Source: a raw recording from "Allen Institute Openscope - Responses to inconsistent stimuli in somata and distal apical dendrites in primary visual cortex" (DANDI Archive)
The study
Mice were habituated to head-fixation on a running disc and to repeating visual sequences with consistent features. Inconsistent events were then introduced during two-photon imaging of cell bodies or distal apical dendrites of layer 2/3 or layer 5 pyramidal neurons in primary visual cortex.

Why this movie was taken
It is one of many sessions collected to compare responses across compartments and with experience; this excerpt was not chosen for its content. Awake female, 92 days old, Cux2-CreERT2;Camk2a-tTA;Ai93; layer 2/3 cell bodies, 175 µm deep. One grey panel: GCaMP6f, brighter when calcium rises. Gabor images A, B, C, D then grey, 0.3 s each, repeat every 1.5 s (first A at 1.5 s); mean orientation varies between repeats. An inconsistent image replaces D at 20.4, 21.9 and 23.4 s. Recorded running velocity is 0 throughout; mean pupil diameter is 0.27 mm at 26-30 s and 0.47 mm at 30-32 s. 160 frames, 0-47.58 s, about 0.3 s each (9 raw frames averaged, so faster changes are blurred). 0.781 µm/pixel, field about 390 µm. Motion-corrected by the authors, cropped, lightly smoothed, fixed contrast, no bleaching correction; may be rotated or mirrored.

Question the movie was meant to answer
Do layer 2/3 cell bodies change in fluorescence during the sequences, which ones and when, and does activity differ around the inconsistent images?

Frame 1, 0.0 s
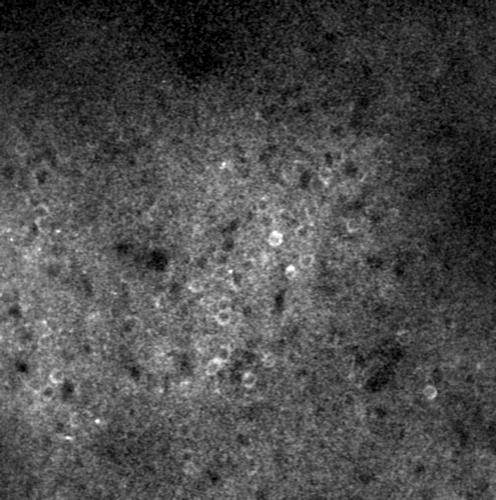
Layer 2/3 pyramidal neurons of primary visual cortex are resting or only sparsely active here, before the excerpt's first A image at 1.5 s. These excitatory cells receive visual drive from layer 4 and feedback from higher areas onto their dendrites, while local interneurons hold their firing low. When a cell spikes, voltage-gated channels admit calcium, which binds GCaMP6f and brightens it; the signal decays over hundreds of milliseconds, so it reports recent spiking.

GCaMP6f fills the cytoplasm and is largely kept out of the nucleus, so the somata appear as thin rings about 10 µm across. The haze between them is neuropil, the mixed dendrites and axons of labelled cells, and the tiny bright points are probably processes cut in cross-section. Dark gaps are probably blood vessels and unlabelled cells. The dimmer margins may reflect uneven light or overlying vessels, so they need not mean quieter tissue.

Two neighbouring somata near the centre outshine the rest, one as a bright ring and one with a bright cap. They may have just fired, or simply express more indicator; one frame cannot tell. The repeating sequence will test which cells follow particular images or orientations, and the replaced D whether a violated expectation changes their firing.

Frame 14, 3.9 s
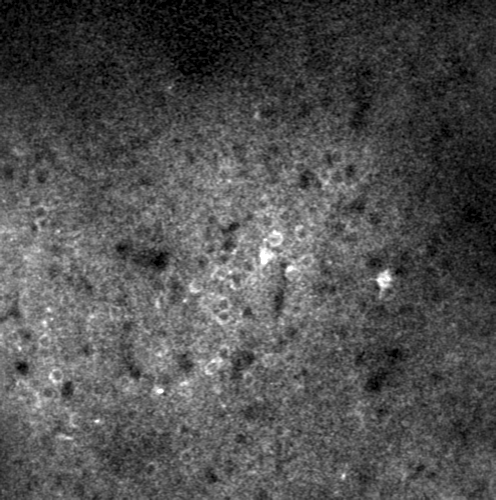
Single pyramidal neurons fire in brief, scattered bursts while most of their neighbours stay near baseline, the sparse activity known from layer 2/3, where strong inhibition keeps most cells below threshold. A soma beside the central vessel gap is bright at 1.8 s and dim by 2.7 s. A ring-shaped cell flares at 3.3 s and is faint again by 3.9 s, when two other somata are brightest, one of them with short stubs that are probably its proximal dendrites. Such quick fading suggests short spike bursts, with calcium then pumped out.

The order fits different cells preferring different images or orientations, but two repeats cannot establish tuning. One cell also brightened at 1.2 s, before the first A, so some firing is spontaneous or driven by earlier input.

The central bright ring and capped soma stay bright throughout, which favours high indicator expression or sustained calcium over one recent burst.

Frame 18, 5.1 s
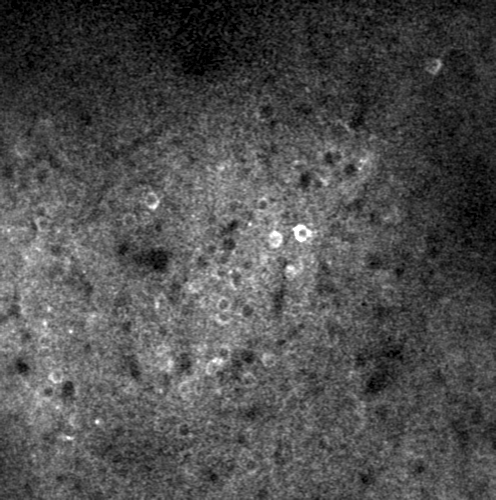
The pyramidal neurons pass activity from one small set to another, each firing a burst and then clearing its calcium. The two somata brightest at 3.9 s persist at 4.2 s, after D gives way to grey, and have mostly faded by 4.5 s. At 4.2 s the central ring-shaped cell flares and fills in, and a thin process lights up from its soma, probably a proximal dendrite loaded with calcium by back-propagating spikes. It fades through 4.8 s, so this cell does fire on top of its bright baseline, refining the earlier expression-based reading. A cell near the field's edge also lights at 4.2 s but dims more slowly.

By 4.8 s, with the third repeat under way, a neighbour about 20 µm away flares and stays bright at 5.1 s. It is the ring cell of 3.3 s, so it has now fired during B in two successive repeats, which favours a response to A or B over spontaneous firing, though two repeats are few. A weaker distant cell joins it. Such close neighbours firing at different moments fits the intermixed tuning known from mouse visual cortex. The central flare during grey could be a delayed D response or an offset response.

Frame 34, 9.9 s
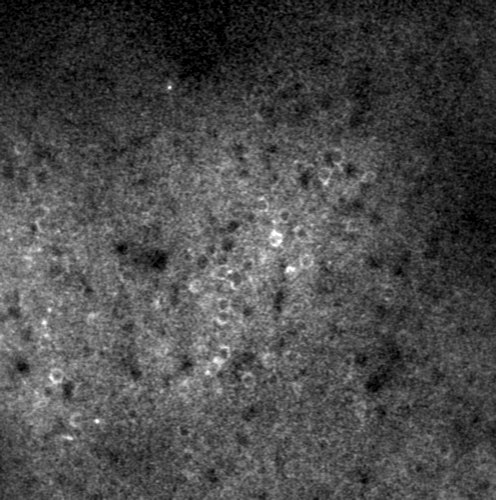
The layer 2/3 pyramidal neurons keep handing activity between small groups, and one soma now fires repeatedly around the start of the sequence. The cell next to the central bright soma has cleared its burst by 6.0 s, leaving a faint ring. A soma beside the elongated vessel gap fires at 5.7 s, as D gives way to grey, and has nearly cleared by 6.0 s. One of the two somata of 3.9 s brightens again, weakly and alone, at 6.9 s, at D onset.

A soma below the central cluster is bright from 7.2 s, in grey, to 8.1 s, in C, with a short stub that is probably a proximal dendrite. It is dim at 8.4 s, bright again at 9.0 s as A begins, and faded by 9.9 s. The same soma fired at 3.0 s, also at A onset, so a late D, offset or early A response that recurs is possible. It was quiet at 6.0 s and its activity outlasted that phase at 8.1 s, perhaps because orientation differed or because firing varies from trial to trial.

A different ring-shaped neighbour joins at 7.5 s and peaks at 7.8 s, and another cell fires at 9.0 s. The central soma and capped cell remain bright, supporting high expression or sustained calcium.

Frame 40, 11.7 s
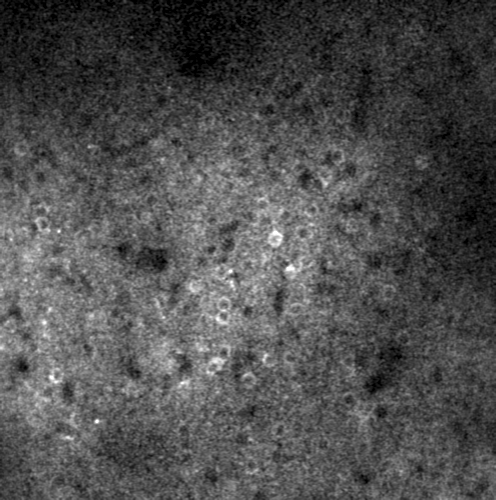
The layer 2/3 population again hands activity between single cells, this time with one stronger, longer response. The ring-shaped pyramidal neuron near the field's edge brightens at 10.2 s, as D gives way to grey, and fades through 10.8 s. A cell beside a small dark gap, barely detectable at 9.9 s, then begins to glow at 10.5 s as the next A starts, peaks around 11.1 s, is still bright at 11.4 s, and is lost in the neuropil again by 11.7 s.

Its climb over about 0.6 s suggests spikes continuing through A and B, because a single short burst would peak sooner with GCaMP6f. It looks solid rather than ringed, probably because the plane cuts the soma above or below its nucleus; a thick dendrite is less likely at about 10 µm across. It had also brightened more weakly at 7.8-8.1 s, during B and C, so a preference for the middle of the sequence is possible, with spontaneous firing the alternative. A ring cell below the central cluster flares only briefly at 10.8 s, during B, the image at which it peaked at 7.8 s.

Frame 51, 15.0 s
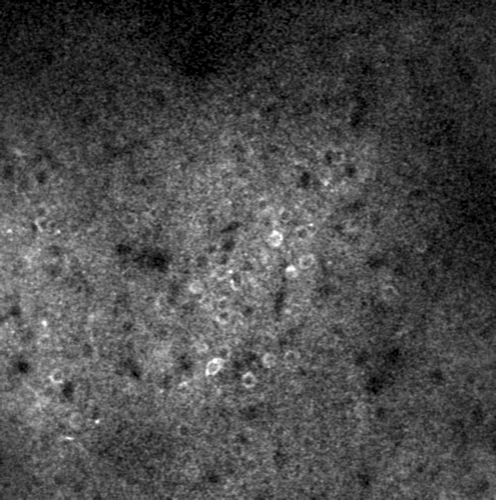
Several pyramidal neurons take brief turns at different points in the sequence. A soma at the upper edge of the central population lights at 12.6 s, during C, the image at which it brightened weakly at 6.6 s. At 12.9 s, as D begins, a soma beyond it flares and has almost faded by 13.2 s. This is the more distant of the two somata of 3.9 s; it has now brightened near D onset at 3.9, 6.9 and 12.9 s, which favours a C or D response over chance.

Another soma, far from it, lights at 14.1 s, during C, is brightest at 14.4 s and has faded by 14.7 s. A thin process about 20 µm long lights up with it, probably a proximal dendrite loaded with calcium by back-propagating spikes. A separate soma also flares at 14.1 s. Neighbours stay steady as each cell flares, which argues against tissue movement in depth.

At 14.7 s, during grey, an oval ring cell below the central cluster fires, with a second ring beside it, and both are already dimming at 15.0 s as the next A begins. Neither is the soma of 7.5 and 9.0 s, which lay 40-65 µm away. A late D or offset response would fit, as would spontaneous firing.

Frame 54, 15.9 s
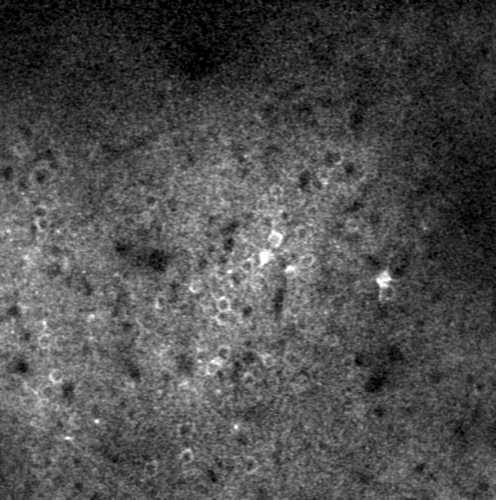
Two pyramidal neurons about 95 µm apart fire together as C gives way to D, after the pair active at 14.7-15.0 s has mostly cleared its calcium. That earlier pair dims by 15.3 s and leaves faint rings, as expected after short bursts. The new somata are inconspicuous through 15.6 s, then by 15.9 s both glow solid and angular, with stubs that are probably proximal dendrites filled with calcium.

They are the same two somata that were brightest together at 3.9-4.2 s, again at D onset: one lies between the central ring and the capped soma, and the other has also fired without its partner at 6.9 and 12.9 s, again near D. A shared, intermittent drive by C or early D is therefore favoured over chance. It need not reach both cells each time, perhaps because mean orientation varies between repeats.

Several fainter rings also look crisper at 15.9 s, some well away from the pair, but single averages are noisy and the unlabelled gaps keep their pattern, so those rings are weak evidence for either firing or a shift in depth.

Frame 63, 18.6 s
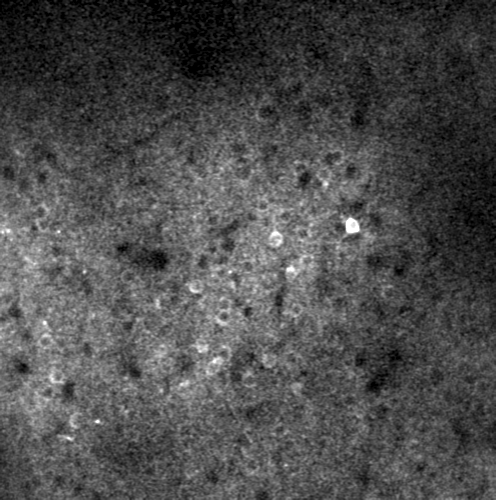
The layer 2/3 pyramidal neurons keep passing activity between small groups, ending with one soma firing strongly while its neighbours stay quiet. The pair from 15.9 s is already clearing its calcium at 16.2 s, as D gives way to grey. The oval ring cell below the central cluster and the ring beside it are then bright, with a third ring above them, and all dim by 16.8 s. The first two also brightened together at 14.7 s, in the grey of the previous repeat, which favours a late D or offset response in both.

Two separate cells are bright at 17.4 s, near D onset, one having started during C at 17.1 s. One clears by 17.7 s and the other by 18.0 s, when a distant cell briefly takes over. At 18.6 s, around the B-to-C transition, a soma that was only a faint ring at 18.0 s becomes intensely bright, probably after a burst of several spikes. It brightened at the same point at 6.6 and 12.6 s, each time less strongly, so a recurring B or early C response is more likely than spontaneous firing.

All this precedes the first inconsistent image, so brief, strong flares also occur during expected sequences.

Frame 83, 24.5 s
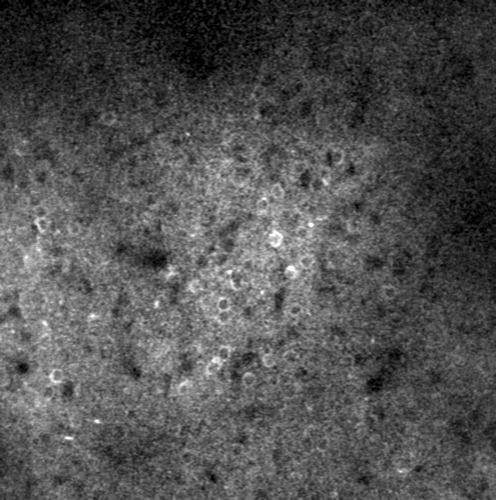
The layer 2/3 pyramidal neurons stay sparsely active through the three inconsistent images, with no shared surge. The soma of 18.6 s dims at 18.9 s but brightens again at 19.2 s, so it fired more than once before becoming a faint ring by 20.6 s. The more distant cell of the 15.9 s pair joins it weakly at 18.9-19.2 s, from the expected D into grey. The neighbour of the central ring fires at 19.8 s, during B, as it did at 3.3 and 4.8 s.

No new cell flares at the first replacement, although a soma already active at 20.0 s is still fading, and the population is similarly quiet just after the second. A small soma below the central cluster flares at 21.2-21.5 s, during B, and again at 23.0 s, during C, before each replacement. At 23.3 s, as the third replacement begins, the cell between the central ring and the capped soma fires and has largely dimmed by 23.6 s. This is the nearer cell of the 3.9 and 15.9 s pair, here without its partner. Because it also fires around expected D images, this is not evidence of a surprise signal.

At 24.5 s the neuropil is about 2-3% brighter across the field, a weak diffuse rise in calcium that makes many rings look crisper without a clear somatic burst.

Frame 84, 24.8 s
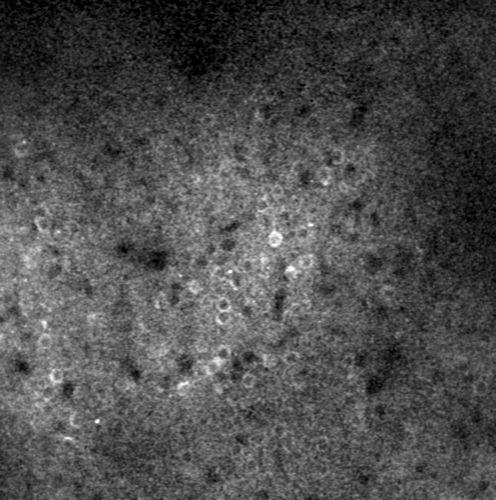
The layer 2/3 pyramidal neurons show no clear new burst as C gives way to an expected D in the first repeat after the inconsistent images; this is among the quietest moments so far. The faint, field-wide brightening of the neuropil at 24.5 s has returned to baseline by 24.8 s, so the crisp rings and small bright processes seen with it fade back too. Such a rise and fall within about 0.3 s is compatible with a brief, diffuse input reaching many dendrites and axons while few somata crossed threshold, though at 2-3% it is only slightly beyond the usual fluctuation.

Movement in depth is a poor explanation, because the dark gaps, probably vessels and unlabelled cells, and the quiet rings keep the same pattern in both moments. Single faint rings differ no more than they do between any two neighbouring moments. The brightening came about 1 s after the third replaced image began, during the B and C of a new sequence, and does not follow the other two replacements in the same way, so it is not evidence for a delayed surprise response. The central soma stays bright.

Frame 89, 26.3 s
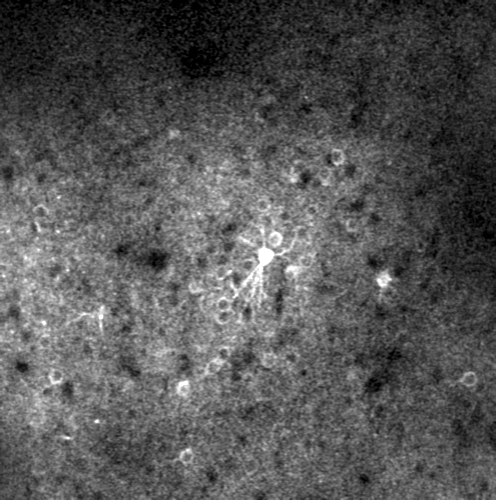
The population produces its largest brief event so far, led by one pyramidal neuron next to the central ring cell. It was inconspicuous at 26.0 s; the 26.3 s average, which runs from the end of C through most of an expected D, shows its soma filled with signal and its dendrites standing out for about 45-50 µm. Back-propagating spikes probably opened calcium channels along them after an intense burst, perhaps with local dendritic spikes added.

Its partner about 95 µm away fires at the same time, and both occupy the positions of the pair of 3.9 and 15.9 s, again around C to D. That favours shared intermittent drive. At least six other somata across the field brighten more weakly, a branched process far away lights up, and the neuropil brightens by roughly 3-7% in every part of the field, most in the part containing that process. Many unseen dendrites and axons were therefore probably active too. A strong shared visual or spontaneous input would fit; so would a brief aberrant synchronous discharge, reported in 1 of 7 mice of this genotype [PMC5604087], which one event cannot establish. The dark gaps stay in place and stand out more, which fits a rise in calcium better than a change of focus.

Earlier, a different soma flared from 25.1 to 25.4 s and had nearly cleared by 25.7 s.

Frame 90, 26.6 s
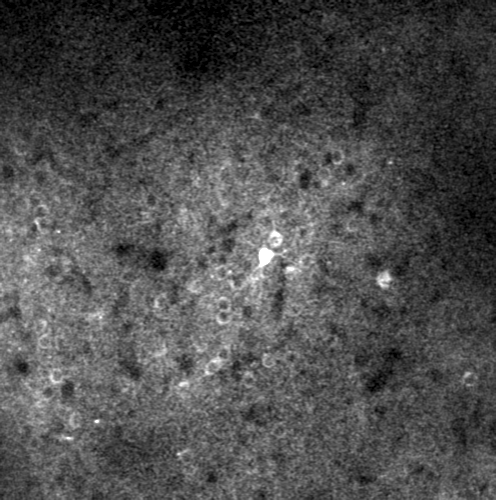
The strongly firing pyramidal neuron still holds high calcium in its soma as D gives way to grey, while its dendritic signal has fallen by about 70% within 0.3 s. Thin dendrites, with more membrane for their volume, usually clear calcium faster than the soma, and the soma may also still be spiking. It is too bright at this contrast to tell whether it is rising or falling.

The diffuse neuropil brightening of 26.3 s has vanished altogether in the same 0.3 s, as has the distant branched process, so the drive to most dendrites and axons was brief. Movement in depth is not needed to explain the loss, because the quiet rings and unlabelled gaps keep their pattern as the dendrites fade.

The partner soma about 95 µm away stays nearly as bright, while several of the weaker somata active at 26.3 s have faded, so most of them probably fired fewer spikes. No further strong burst appears as this expected D ends; its response, if it was one, was the event already seen at 26.3 s.

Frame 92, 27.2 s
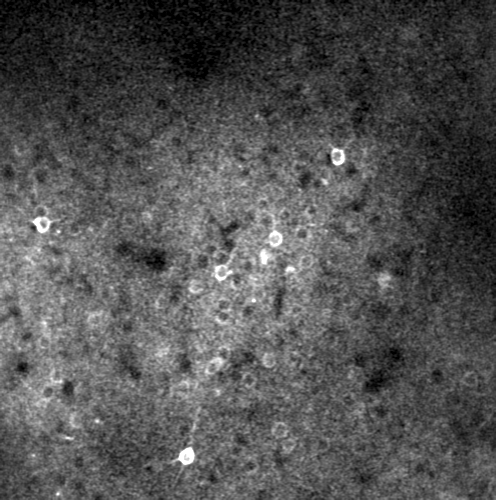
Four pyramidal neurons spread over more than 250 µm become strongly active while the earlier burst pair clears its calcium. Fewer somata take part than at 26.3 s, but most of these four are brighter, and the neuropil rises again, by about 2-4%. The intensely active cell by the central ring shrinks and dims through 26.9 s, settling the doubt about whether it was still rising, and its partner is a faint patch.

An upper ring cell flares first, at 26.9 s, as grey gives way to A, and brightens further by 27.2 s. Three more join at 27.2 s, as A gives way to B, including the lowest soma, whose thin process extends about 40 µm and is probably a dendrite loaded by back-propagating spikes. The upper and lowest cells had both brightened weakly in the 26.3 s event.

The stagger suggests separate drives: an offset or early A response in the first cell, an A or B response in the others. Shared spontaneous input fits too, since the pupil is small and slow synchronous fluctuations are known in quiet wakefulness [PMC6331430].

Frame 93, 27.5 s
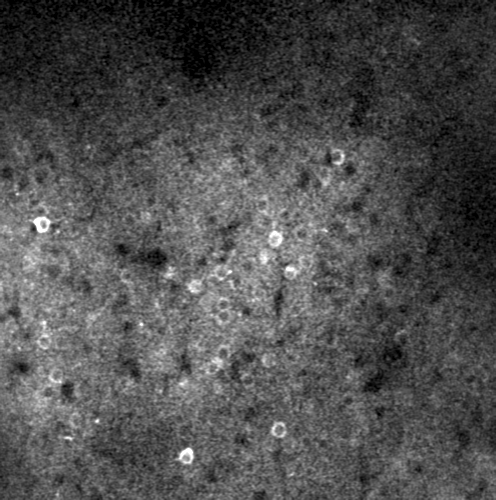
The four co-active pyramidal neurons part ways as B gives way to C, so the event lasts only briefly in some of them. The cell near the central cluster drops to a faint ring with a bright stub within 0.3 s, and the upper ring cell dims to less than half. The lowest soma dims only partly, enough to show its dark nucleus again, and its long process is lost, probably because the thin dendrite clears calcium faster. The fourth cell, near the field's edge, stays about as bright, so it probably fired more spikes or is still spiking. These different time courses weaken the idea of a single uniform drive but do not exclude shared input at onset.

A ring about 75 µm from the lowest soma brightens, possibly an A or B response; the same cell fired at 8.7-9.3 s, around grey and A, so its preference is unclear. The neuropil has largely returned toward baseline, and quiet rings and gaps keep their pattern, so the tissue has probably not moved in depth. The strongly firing cell from 26.3 s continues clearing.

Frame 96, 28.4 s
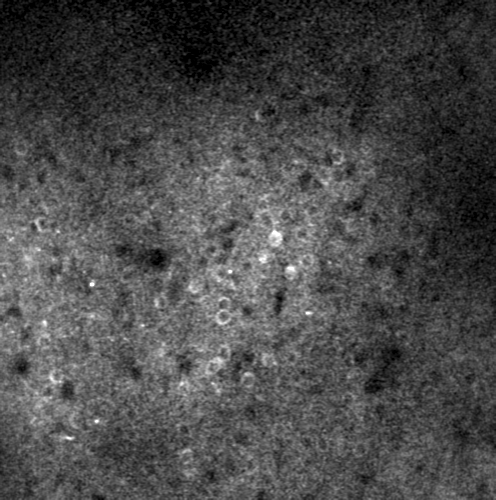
The co-active pyramidal neurons clear their calcium over roughly a second, while the cell that led the 26.3 s event fires again. The cell near the field's edge drops sharply by 27.8 s, so its firing had probably stopped by about then. The upper ring cell fades alongside it, and the ring that brightened at 27.5 s is lost by 28.1 s, as expected after a short burst. The lowest soma lingers through 27.8 s and fades to near baseline only by 28.4 s, perhaps because it spiked longer or loaded more calcium.

The cell beside the central ring had almost cleared by 27.5 s, but it nearly doubles in brightness at 27.8 s, as D begins, and declines again through 28.4 s. This is weaker than at 26.3 s and comes without a clear flare in its partner 95 µm away. It nevertheless gives this cell responses around D in two successive repeats, which supports C-to-D drive for it and shows that the pair need not act as a unit. No strong burst is seen in other cells through this D and grey.

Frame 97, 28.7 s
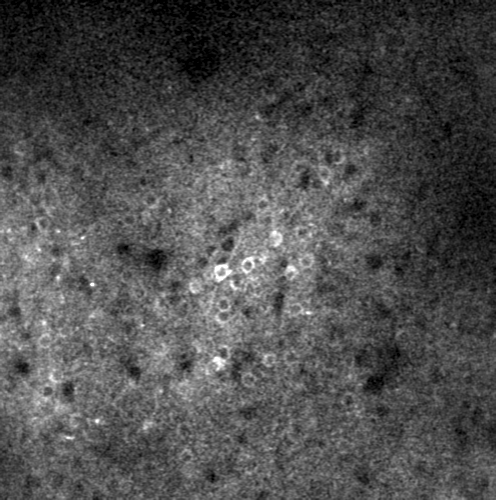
Two neighbouring pyramidal neurons, about 20 µm apart beside the central cluster, probably fire together as A gives way to B. At 28.4 s one was a faint ring with a small bright stub and the other was not distinguishable; by 28.7 s, about 0.2 s into A, both are thick, bright rings around dark nuclei. A third soma about 75 µm below brightens in a solid, irregular patch.

The brighter ring is the cell near the central cluster that joined at 27.2 s, also between A and B, and it had lit faintly at 12.0 s, during A. That favours a response to A that recurs in some repeats, most likely two in succession here, though spontaneous firing remains possible. Its neighbour had brightened only weakly before, around D at 15.9 and 17.4 s, so the two cells need not share a preference.

The quiet rings and dark gaps keep their pattern from 28.4 to 28.7 s, so a change of focus is unlikely to have revealed this pair; calcium is the better explanation.

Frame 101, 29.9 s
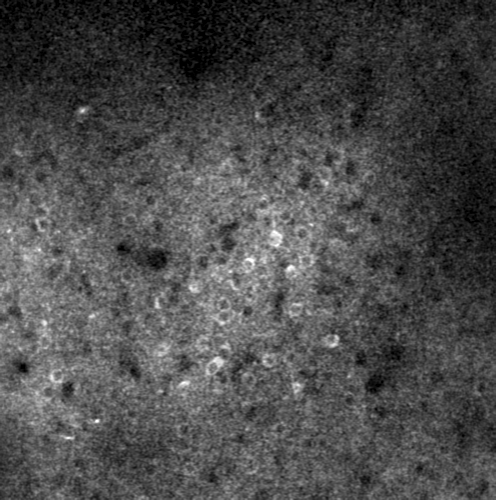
Layer 2/3 pyramidal neurons fire in staggered groups through B, C and D, then most fade as grey continues. The stubbed ring cell from 28.7 s stays bright at 29.0 s, from B into C, when a distant lower soma lights with thin processes, probably dendrites, and a cell above the large dark gap brightens.

By 29.3 s, as D begins, the stubbed cell has faded and the other member of the 28.7 s pair fires intensely. A cell about 90 µm away brightens with it, and both peak at 29.6 s, when D gives way to grey and the soma beside the elongated vessel gap joins, as it did at this phase at 5.7 s. The two strongest are not the pair of 15.9 and 26.3 s: one lies about 20 µm and the other over 60 µm from those somata. They did brighten together weakly at 17.4-17.7 s, also around D, so they may form a second intermittently co-active pair, though low-arousal synchrony remains possible.

All three are much dimmer by 29.9 s, falling to less than half in 0.3 s, which fits spiking that had stopped by about 29.6 s. As the sequence was expected, this strong event cannot be a surprise response to a replaced D.

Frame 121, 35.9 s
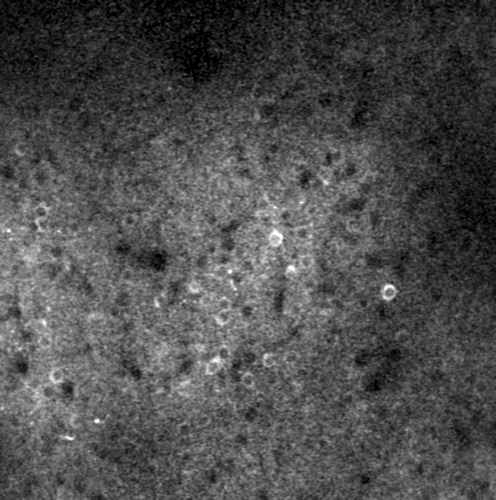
The layer 2/3 pyramidal neurons return to firing mostly one or two at a time after the multi-cell events of 26-30 s. The 29.9 s group is faint by 30.8 s, when the edge cell of 27.2-27.8 s is fading from a burst at 30.5 s, in C. The soma beside the elongated vessel gap then fires at 31.1 s, from D into grey, and at 32.0 s, around C. Having fired at 5.7 and 29.6 s, also from D into grey, it repeats that phase without being confined to it. It has mostly cleared by 32.9 s.

A cell above the large dark gap becomes intensely bright from 33.5 s, in C, to 34.1 s, in grey, with short dendritic stubs suggesting many spikes; it is gone by 35.0 s. It had fired more weakly at 4.8-5.1 and 29.0-29.3 s, so the middle of the sequence is favoured. At 35.9 s, as grey gives way to A, an isolated cell lights around a clear dark nucleus.

The pupil widened at 30-32 s without running. Dilation is known to accompany smaller slow fluctuations in cortex [PMC6331430], so arousal may explain the sparser firing, but activity was just as sparse at 24-26 s with a small pupil, which weakens the link.

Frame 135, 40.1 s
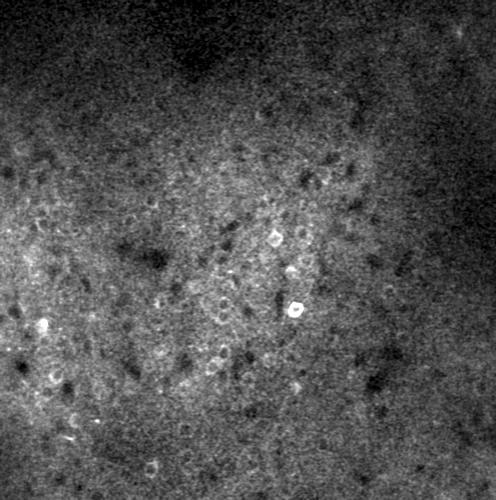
The layer 2/3 pyramidal neurons keep firing in small, changing sets. The isolated cell of 35.9 s is only a faint ring by 36.5 s, as expected after a short burst, but it fires again at 36.8-37.1 s, from D into grey, so it shows no single preferred phase. A ring cell near the large paired dark gaps is active at 37.4 s, as grey ends, and a soma capping the elongated vessel gap at 37.7-38.0 s, during B and C; that soma also fired in B at 1.8 s. A cell at the field's edge follows at 38.6 s, as D gives way to grey.

At 40.1 s, again from D into grey, a neuron beside that vessel gap becomes intensely bright around a dark nucleus, having been a faint ring at 39.5 s, so it probably fired many spikes. The steady central soma and capped cell argue against focus. It is the soma of 5.7, 29.6, 31.1 and 32.0 s, and all but the last came as D gave way to grey, which favours a recurring D or offset response that most repeats lack. A second soma about 200 µm away brightens too, perhaps sharing input or by coincidence.

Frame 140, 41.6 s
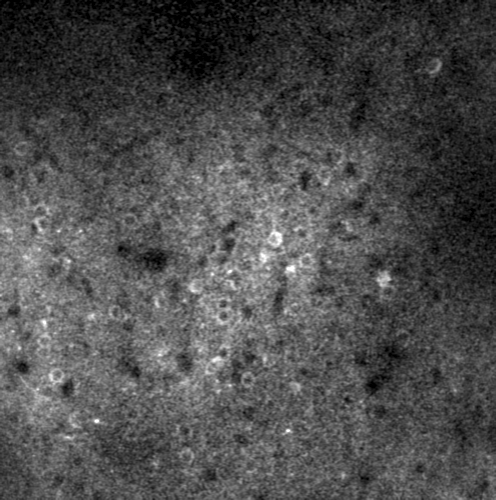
Two pyramidal neurons about 95 µm apart become active together as C gives way to D, after the cell beside the vessel gap has cleared its burst. That cell dims while grey is on at 40.4 s and is only a faint ring by 40.7 s, so its firing was brief. Its distant companion stays bright until 41.0 s and fades by 41.6 s, so they probably did not share one uniform drive.

A soma between the central ring and the capped cell then brightens at 41.3 s, an average that spans the end of C and most of D. Its partner, near the large paired dark gaps, starts with it and is stronger at 41.6 s, as D gives way to grey. They occupy the positions of the pair of 3.9, 15.9 and 26.3 s and fire at the same phase, favouring an unreliable, recurring C-to-D drive over chance, although many repeats lack it and either cell can also fire alone. The response here is weaker than in those three repeats.

Another ring cell flares only at 41.3 s. A cell in the dim margin, the one that lit slowly after 4.2 s, begins to brighten at 41.6 s.

